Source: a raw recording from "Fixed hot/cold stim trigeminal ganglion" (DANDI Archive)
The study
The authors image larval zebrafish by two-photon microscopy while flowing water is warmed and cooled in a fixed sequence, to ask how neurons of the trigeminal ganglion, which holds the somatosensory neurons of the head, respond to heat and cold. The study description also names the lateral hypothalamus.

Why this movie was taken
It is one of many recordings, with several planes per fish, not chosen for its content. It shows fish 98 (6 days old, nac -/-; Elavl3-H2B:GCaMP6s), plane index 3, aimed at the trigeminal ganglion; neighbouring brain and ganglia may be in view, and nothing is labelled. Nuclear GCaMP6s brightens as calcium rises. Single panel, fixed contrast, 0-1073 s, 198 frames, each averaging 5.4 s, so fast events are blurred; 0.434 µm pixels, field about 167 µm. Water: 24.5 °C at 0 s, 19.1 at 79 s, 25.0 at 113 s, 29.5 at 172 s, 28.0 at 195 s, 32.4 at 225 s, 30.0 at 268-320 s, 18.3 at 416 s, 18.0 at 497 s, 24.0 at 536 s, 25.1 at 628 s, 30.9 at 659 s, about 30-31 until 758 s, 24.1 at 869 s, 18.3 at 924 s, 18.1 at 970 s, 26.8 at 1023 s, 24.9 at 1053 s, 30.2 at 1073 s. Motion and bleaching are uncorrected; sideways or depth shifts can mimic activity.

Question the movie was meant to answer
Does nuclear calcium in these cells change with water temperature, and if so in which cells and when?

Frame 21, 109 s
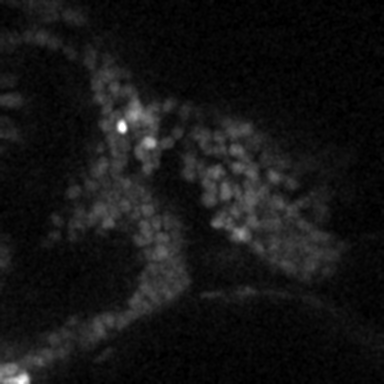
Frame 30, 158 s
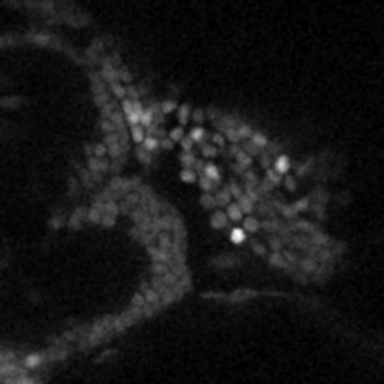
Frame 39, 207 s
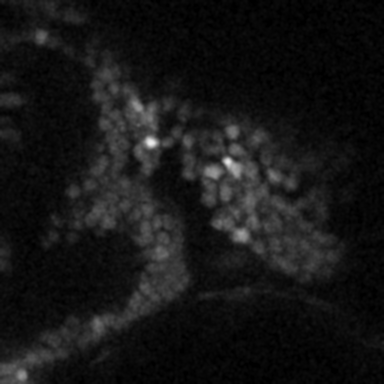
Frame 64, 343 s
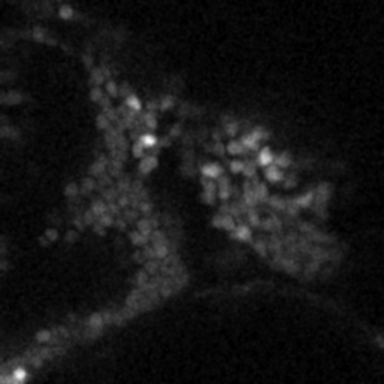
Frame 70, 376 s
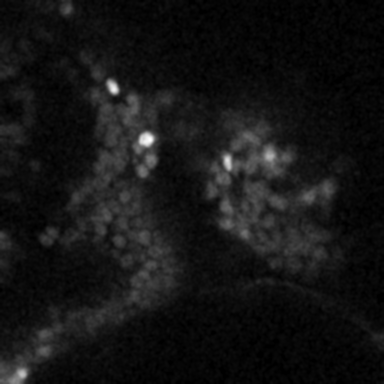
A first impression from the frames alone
A brain cluster raised nuclear calcium in all three cold periods and faded in warmth. The frames show these nuclei brightest at 76-92 s, 452-534 s and 926-980 s, near 18-22 °C. They faded from about 135 to 200 s with the view steady, so focus alone is a poor explanation there. Inference: these are central neurons with sustained cold drive, from trigeminal input, direct thermosensitivity or an arousal state. The best candidate thermal signal in this movie is in the brain, not in the targeted ganglion.

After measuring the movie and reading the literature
Brain cell cluster brightens whenever water turns cold
In one larval zebrafish, a small patch of brain nuclei at the picture's edge brightened in all three cold spells of each of two recordings, weakly in one of the six, and mostly stayed brighter than in milder or warmer frames at similar apparent depth; its true depth was not tracked.

What was not tested comes first. These are single-plane movies, so true depth was not tracked; the cluster is cut by the frame edge, so single nuclei were not traced; four movies of three other fish show no identifiable counterpart. The finding is about one patch in one fish.

In that patch the brightening is real in the pixels. In plane 3 it averages 0.82 below 19.5 °C and 0.36 above 27 °C, with rises in three of three cold episodes. Plane 2 of the same fish, a separate run, shows three of three, the first weak.

Focus is the serious alternative, because depth drifts with temperature (r about -0.62). I matched cold frames to frames above 23 °C using the arm right beside the patch as the depth guide. Of matched cold frames, 31 of 33 in plane 3 and 31 of 32 in plane 2 were brighter, with episode ratios of 1.63-2.08 and 1.18-1.56, while the arm itself stayed at 1.01-1.08. Sixteen of 49 and 14 of 46 cold frames had no match, and frames within an episode are not independent. With a field-wide guide, only the patch's own block of 963 reached its ratio in plane 3. At similar apparent depth, warm plane 3 is dim (0.38) and cold plane 2 bright (0.58).

Several measurements go the other way. Local control weakens the plane 2 correlation from -0.75 to -0.36. The patch is only moderate at 405-445 s, already cold, at the depth extreme. Neighbouring nucleus A is almost as bright in neutral as in cold water in plane 3, and not significant in plane 2, so 'a cold cluster' overstates it. Other blocks, especially top left in plane 2, show similar or larger cold ratios. A nearby heat patch did not survive depth control.

Could processing have made this? Averaging 5.4 s blurs flashes but cannot tie them to cold; clipping understates the peaks; one fixed contrast rules out rescaling within a movie. A single optical section without motion correction could produce part of it, and a tilt confined to the edge is not excluded.

I hold real cold-associated calcium in this patch at about 70%. The cause is untested: trigeminal input, direct cold sensing, arousal, movement, or slowed calcium clearance. The region is unregistered. The better-signal-than-ganglion claim is unsupported.

The record has no paper, and ten searches found no report of such cells. The nearest paper opened (PMC13121368) only cites preoptic temperature signals in zebrafish. Mammalian cold-sensing neurons are known (abstract). What is new is the location, in one fish.

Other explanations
1. Focus, tilt or edge crossing alone (about 18%). For: drift follows temperature; depth proxies explain 53-77% of temperature in the main movie; the patch is at the frame edge; it dims at the depth extreme; the effect weakens with stricter control in plane 2 (-0.75 to -0.36). Against: matched ratios above 1 in all six episodes (1.18-2.08) while the adjoining arm is 1.01-1.08; nuclei flash singly.
2. Slower calcium clearance or brighter sensor in cold, without more firing (about 10% as sole cause). For: nucleus A is active at several temperatures. Against: tissue blocks have median cold ratio 0.97-0.98. An indicator effect limited to very active cells is not excluded.
3. Movement or arousal in cold: this is a cause of real calcium, not an alternative to it; no behaviour is recorded.
4. Chance slow activity (about 2%): six of six episodes; same-clock correlation between runs 0.55.

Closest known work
Nearest opened: PMC13121368. It cites Palieri et al. 2024 (not opened) for a zebrafish preoptic role in navigation by deviation from optimal water temperature; same: central temperature-related processing in larvae; differs: its own experiments are acoustic and it shows no cold-excited cells. Left as new: a patch beside the eye with sustained brightening in cold, in one fish.
PMC5025543 (opened): an 18 °C cold stimulus increases dark avoidance in larvae; no neural recording of cold.
PMC6799978 (opened) and PMC9095721 (opened): larval hypothalamic activity in feeding or social isolation; the retrieved passages report no cold-water response.
PMC7182431 (not opened; abstract opening): cold-sensing preoptic hypothalamic neurons in mammals; same sign, different animal.
PMC5282529 (not opened; abstract): larval hypothalamic NPVF neurons suppressed by noxious stimuli; opposite sign.

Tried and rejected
1. Plane 2 in laterally registered coordinates gave no correlation (0.07); shifts up to 8.9 px moved the edge cluster out of the box and replicated border rows, so raw coordinates with shift matching were used.
2. The rotation null passed a control arm region in plane 2, so it was too lenient; replaced by matched pairs, block ranking and phase randomisation.
3. Pixel map with field-wide depth components: effect weaker (minimum tip r -0.63 main, -0.50 plane 2), and the tip was not unique: about 1% of tissue blocks in both planes had r below -0.6, including a top-left patch not resolved from focus.
4. In plane 2 top-left blocks had larger cold ratios than B (up to 1.78).
5. Heat patch: matched hot/neutral 1.75 and 1.56 (20/26, 24/32 brighter), but partial r 0.01 and 0.18; not claimed.
6. 'Signal in brain, not ganglion': mean ganglion brightness follows warmth (r 0.83), confounded by depth; the comparison is not supported.
7. Correction: an earlier draft said every matched cold frame was brighter; under local matching it is 31/33 and 31/32.

